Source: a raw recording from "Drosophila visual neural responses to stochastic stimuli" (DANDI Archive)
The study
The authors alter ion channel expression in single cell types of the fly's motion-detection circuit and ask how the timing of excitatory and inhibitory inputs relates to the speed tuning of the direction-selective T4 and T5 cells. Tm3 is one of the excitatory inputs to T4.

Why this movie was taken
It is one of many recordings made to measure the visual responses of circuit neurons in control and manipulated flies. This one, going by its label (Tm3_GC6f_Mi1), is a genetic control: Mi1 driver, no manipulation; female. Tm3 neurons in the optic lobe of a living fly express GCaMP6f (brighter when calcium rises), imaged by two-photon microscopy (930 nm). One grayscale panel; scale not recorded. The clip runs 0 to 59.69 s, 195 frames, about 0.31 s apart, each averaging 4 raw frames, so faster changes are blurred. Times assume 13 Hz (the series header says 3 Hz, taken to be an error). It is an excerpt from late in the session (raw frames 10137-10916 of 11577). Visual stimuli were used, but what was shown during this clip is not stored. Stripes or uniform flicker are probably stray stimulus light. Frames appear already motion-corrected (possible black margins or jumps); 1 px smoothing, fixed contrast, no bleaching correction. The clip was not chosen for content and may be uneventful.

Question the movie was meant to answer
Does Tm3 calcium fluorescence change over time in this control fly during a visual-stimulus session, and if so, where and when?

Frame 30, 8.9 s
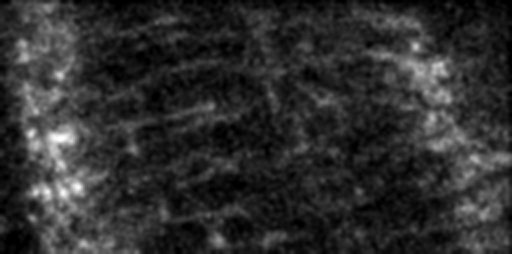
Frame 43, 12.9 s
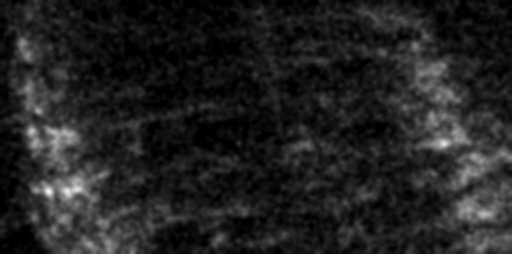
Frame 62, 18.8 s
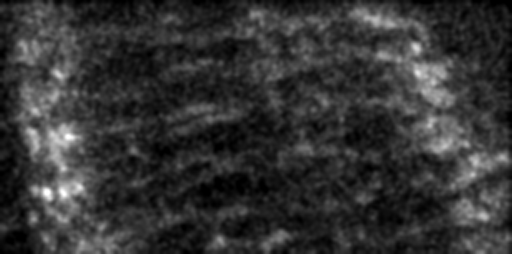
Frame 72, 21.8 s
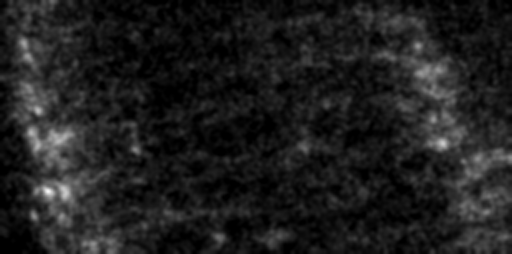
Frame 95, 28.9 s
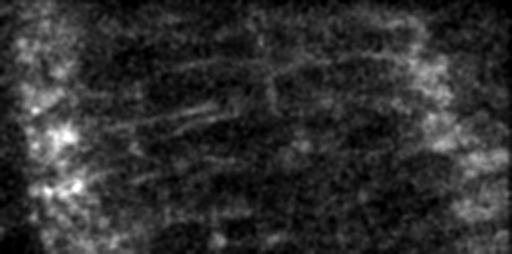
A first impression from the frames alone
The fast clump peaks seem phase-locked: each raised phase repeats a peak-dip-peak sequence. The notes treat the clumps' fast changes as irregular bouts on top of the 10 s cycle. Lined up across cycles, they recur. A first peak falls at 8.9, 18.8, 28.9, 39.1-39.4 and 59.4 s, about 1.5-2 s after upper-column onset. A dip follows at 9.8, 19.4-20.3, 30.2 and 40.0 s. A second peak comes at 10.5, 20.6, 30.8, 40.6 and 50.5-50.8 s, and in some cycles a third near 11.7, 31.7-32.3 and 41.8 s. Same-numbered peaks are close to 10 s apart, and successive peaks within a phase are about 1.2-1.9 s apart. Tm3 arbors may therefore follow a slow luminance modulation or a sequence repeated in every presentation (inference). Freshly drawn noise each time would not be expected to repeat like this, so a fixed or periodic stimulus is more likely. It also recasts the 40.0 s dip, first read as partly a focal jump, as one instance of a recurring trough.

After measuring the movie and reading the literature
Tm3 flicker partly repeats every ten seconds
In one fly's Tm3 visual neurons, a rapid bright-dim-bright sequence recurred at similar moments in four of five fully recorded ten-second cycles, as expected if some of the visual display was repeated, although what was shown is not known.

Missing first: the deciding test, folding all raw frames against the stimulus log, cannot be run here. The cause is therefore inferred.

Tm3 cells carry brightness increments to T4. Besides rising and falling every 10 s, their arbor clumps flicker within each raised phase, and the first reader proposed that this flicker is the same each time. In 4 of 5 fully recorded raised phases the clumps show a peak, a dip and a peak at matching times; the fifth lacks the first peak, and the second lacks the third peak. 'Each raised phase' is too strong.

The recurrence exceeds chance. Because the onset was chosen after looking, I tested the whole cycle without a chosen window: 33 peak coincidences against 20.8 +/- 3.5, p=0.003. The waveform also recurs (0.25 against 0.01 +/- 0.09), including on the plateau alone (p=0.02). Against this, only 3 of 10 cycle pairs agree strongly, 3 of 10 are negative, peak times favour 10.0 s only weakly over 8.5 s, and the whole-field brightness test falls to p=0.055 once motion is removed. Upper columns and dim background share the recurrence, so it is not a property of the clumps.

Could processing have produced it? Averaging four frames blurs faster events and can merge or shift peaks by about 0.3 s, but cannot create a 10 s recurrence. The fixed contrast clips the brightest clump pixels (12% in the worst frame), flattening peaks only. The excerpt limits us to about six cycles, which is the main weakness. Motion correction leaves displacement that is mildly cycle-locked in the raised phase, yet it explains 5% of the fast variance and its removal leaves the recurrence; z movement is unmeasured. A single optical plane cannot separate Tm3 cells from out-of-focus light, so the shared background remains ambiguous.

In other flies, fast spatial patterns recur at 10.13 s in 4 of 5 movies after motion removal, and global brightness in 3 of 5; the fly with irregular bursts shows neither. No common waveform was established.

The best explanation, at about 70%, is a presentation of about 10 s repeated with at least partly the same content. This speaks against wholly fresh noise in every cycle, but does not show a frozen sequence: an equal-sized frozen component would have given 0.51, whereas 0.2-0.25 was seen.

The nearest paper opened uses repeated noise and 10 s flash epochs in Mi1 and feedback cells (PMC13211874). The source paper could not be opened and may describe the repeats outright. What remains new is only the Tm3 case. The finding mainly recovers experimental design from the pixels.

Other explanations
(1) Fresh stimulus each cycle plus a shared onset response and chance alignment, about 15%. For: two of five phases disagree; few cycles. Against: plateau-only recurrence p=0.02; recurrence in other flies, though onset responses could contribute to that whole-cycle test.
(2) Cycle-locked brain motion or focus change, about 8%. For: displacement is cycle-locked within the raised phase (p=0.01 in left-band x, 0.03 in right-band y); z cannot be measured. Against: 5% of variance, preserved contrast at the dips, survival after regression.
(3) Stray stimulus light as sole cause, about 5%. For: the dim background repeats most strongly; it may also be out-of-focus neuropil. Against: fast changes scale the clump pattern (gain r=0.95) rather than add an offset (r=-0.33); recurrence persists without background.
(4) An internal Tm3 rhythm, about 2%. Against: the same 10.1 s period in separate flies.

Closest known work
Nearest: PMC13211874 (opened). Fly Mi1 and C2/C3 calcium responses to 20 Hz ternary noise, averaged over two epochs when repeated, and a 10 s full-field flash epoch. Same: repeated stimuli and 10 s periodic epochs in early visual neurons. Differs: Mi1 and C2/C3 rather than Tm3; no cycle-locked peak sequence in the passages read. Left as new: only the case itself, Tm3 flicker recurring in one fly.
PMC8371135 (opened): ternary noise and bars in Tm9 and related cells; other cells, receptive fields only in the passages read.
PMC9651947 (opened): repeated identical stimuli in fly visual projection neurons with shared trial-to-trial gain changes; resembles the cycle-to-cycle failures here, in other cells.
Not opened: the source paper PMC9474608 and PMC7003801 (not in the open collection).

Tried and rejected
Phase-randomised surrogates were dropped because they preserve the autocorrelation under test. A shared waveform across flies was tested by best shift and not found. Motion, focus and background were tested and rejected as sole causes in the main movie, and motion in the others. Could not be run: folding the full 11577-frame recording without averaging and comparing with the stimulus log, since neither is available here. Aligning flies by absolute raw frame number was not attempted because the period is not known precisely enough. Ten searches were used.

